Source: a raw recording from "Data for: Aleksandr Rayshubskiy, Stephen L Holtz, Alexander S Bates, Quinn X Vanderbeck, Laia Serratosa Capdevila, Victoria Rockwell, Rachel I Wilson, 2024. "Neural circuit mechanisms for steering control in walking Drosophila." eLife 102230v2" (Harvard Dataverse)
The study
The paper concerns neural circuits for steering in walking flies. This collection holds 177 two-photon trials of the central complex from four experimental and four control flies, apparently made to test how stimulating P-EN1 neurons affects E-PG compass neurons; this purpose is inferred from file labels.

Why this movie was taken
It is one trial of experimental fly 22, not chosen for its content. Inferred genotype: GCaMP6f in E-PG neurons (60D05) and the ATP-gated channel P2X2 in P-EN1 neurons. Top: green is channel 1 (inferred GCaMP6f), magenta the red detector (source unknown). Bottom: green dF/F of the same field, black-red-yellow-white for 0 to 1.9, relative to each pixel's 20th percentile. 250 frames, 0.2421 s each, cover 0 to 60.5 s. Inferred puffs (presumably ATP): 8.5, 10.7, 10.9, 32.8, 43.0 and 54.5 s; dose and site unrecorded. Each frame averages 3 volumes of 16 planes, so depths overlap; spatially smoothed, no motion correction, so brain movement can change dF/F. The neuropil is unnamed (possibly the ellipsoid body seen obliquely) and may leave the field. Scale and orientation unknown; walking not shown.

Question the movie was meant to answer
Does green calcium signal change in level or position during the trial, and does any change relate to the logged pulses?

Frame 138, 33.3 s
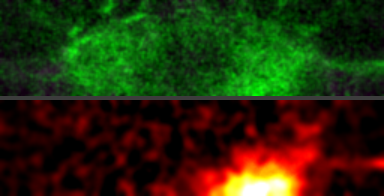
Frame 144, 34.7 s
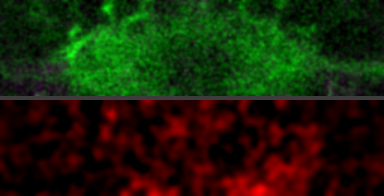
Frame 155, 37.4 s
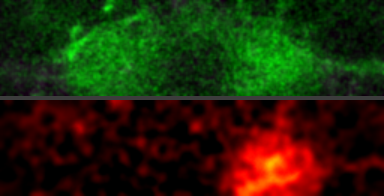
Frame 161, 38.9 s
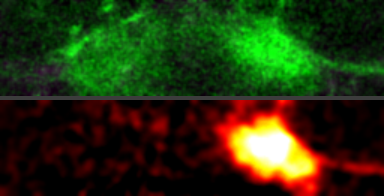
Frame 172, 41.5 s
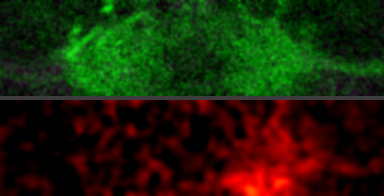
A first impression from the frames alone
Three single puffs are followed by the same edge-centred E-PG pattern from three different starting states. Frames: before the 32.8 s puff a waning bump lay in the opposite flank. Before 43.0 s no bump was visible. Before 54.5 s a weak patch lay deeper in the original flank. Each time calcium rose at the same edge within about a second and then collapsed or moved away. Known: P-EN1s normally push the bump by a relative offset. Inference: a fixed endpoint from different starts looks more like a local reset by a fixed set of ATP-reached P-EN1s than a constant shift from the current position. Unprompted visits to this edge and the unseen part of the ring limit confidence.

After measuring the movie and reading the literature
ATP puffs send the compass to one spot
In 12 of 13 tested puffs in three flies carrying the ATP-gated channel, compass-neuron activity jumped within about a second to a spot that was the same each time for that fly, as the source paper already states.

Two decisive tests could not be run: regression of endpoint on start with random puffs and the whole ring in view, and moving the pipette. The lower ring is cropped and the experimenters timed puffs by hand. 'Reset' therefore rests on few starts plus the paper's own statement.

Compass (E-PG) neurons carry one bump of activity marking heading; P-EN1 neurons push it when the fly turns. The first reader saw three isolated puffs followed by activity at the same cropped edge from different starts, and inferred a local reset.

The observation holds. The right edge rises within 0.25-0.5 s of each puff, from -0.22, 0.02 and 0.14 to 1.88, 1.35 and 1.61 dF/F, with the arm and shoulder spot. Endpoints lie at x = 261, 247 and 265 px and the response maps correlate 0.90-0.93. All three steps exceed every one of 161 puff-free times.

It repeats. With the site chosen from the other puffs, 12 of 13 puffs in four experimental movies of three flies exceed every sham step, against 0 of 14 in two driver-less control flies, one of them dim. Fly 23 uses one site in both trials (centroids 175 and 181 px); fly 19 uses another.

Against this reading: the weak 8.5 s puff fails (0.53 against 0.70). The edge had been active 1.5 s before 43.0 s, so only two fly 22 starts are clearly elsewhere. The opposite bump was already falling before 32.8 s. The pattern also occurs at 17.9 s without a fresh puff. Fly 19's two starts and three of four in fly 23 trial 21 are alike, and the maps in fly 23 trial 25 correlate only 0.22. Cropping and depth projection could make distinct positions look identical; neither averaging nor the measured motion could create puff-locked rises absent in controls.

Seen, then, is puff-locked activity at one projected site per fly. Untested are which P-EN1s were reached, whether they drive E-PGs directly, and whether ring competition removes the old bump.

The paper settles the main point. Methods: ATP was puffed into the protocerebral bridge, generally near glomerulus 4, and 'the bump tended to jump to the same location in every trial', a fact used to obtain large jumps. Jumps after P-EN1 stimulation and rare, probably coincidental jumps in controls are reported, with return to the initial location in 40% of trials. PMC12279373 is thus the nearest known work; the new part is only the per-puff numbers. The finding is real, its interpretation agrees with the authors', and it is already reported.

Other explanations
1. Constant angular shift from the current position (about 5%). For: P-EN1s normally shift the bump; fly 19's two responses had the same start (x 98) and three of fly 23 trial 21's four starts were alike (x 232-250), so those movies cannot tell. Against: fly 22 starts at the left edge and in the deep right flank end at x 261 and 265, and fly 23 39.6 s starts elsewhere (x 184, y 42) with the same end; the paper says same location. True angles unmeasurable.
2. Spontaneous visits or puffs timed to a moving bump (about 2%). For: hand timing, template recurrence at 17.9 s, a decaying visit before 43.0 s. Against: 12 of 13 puffs exceed all sham steps; 0 of 14 in controls, although fly 01's bump moves spontaneously.
3. Brain motion, projection or averaging (under 1% for the event). Registered shifts at most 1 px; three-volume averaging can blur timing by up to 0.24 s but not create a puff-locked rise. Depth projection and cropping could make different 3D positions look identical, so 'same' means same in projection.
4. ATP acting without P-EN1 (about 2%). Against: 0 of 14 in driver-less controls, one of two being dim. Off-target expression of the P-EN1 driver is not excluded.

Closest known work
PMC12279373 (opened; the source, nearest known): same preparation, same stimulation, same-location jump stated in words. Left as new: only the per-puff numbers here.
PMC5440168 (passages opened): optogenetic P-EN activation with E-PG imaging, a functional-connectivity test; no local puff or relocation in the passages read.
PMC10881397 (passages opened): ATP/P2X2 in the bridge but in PFL2 cells, with steering as readout; no P-EN1 bump jump found in the passages read.
PMC10881393 (passages opened): no P2X2 result found.
Green et al. 2019, cited by the source for the procedure and bump jumps, was not found by search and not opened; known only through that citation.

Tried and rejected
Motion, saturation, duplicate frames and red dye flash: not found. Chance: rejected by sham times, circular shifts and a leave-one-out ROI test. Spatial-template test alone: not discriminating, since the pattern also appears at 17.9 s. Suppression of the old bump by the puff: not established, because it was sometimes already waning. Slope regression of endpoint on start: not attempted, too few hand-timed starts and a cropped ring. The first-submitted claim that ring competition erases the bump has been reduced to untested.

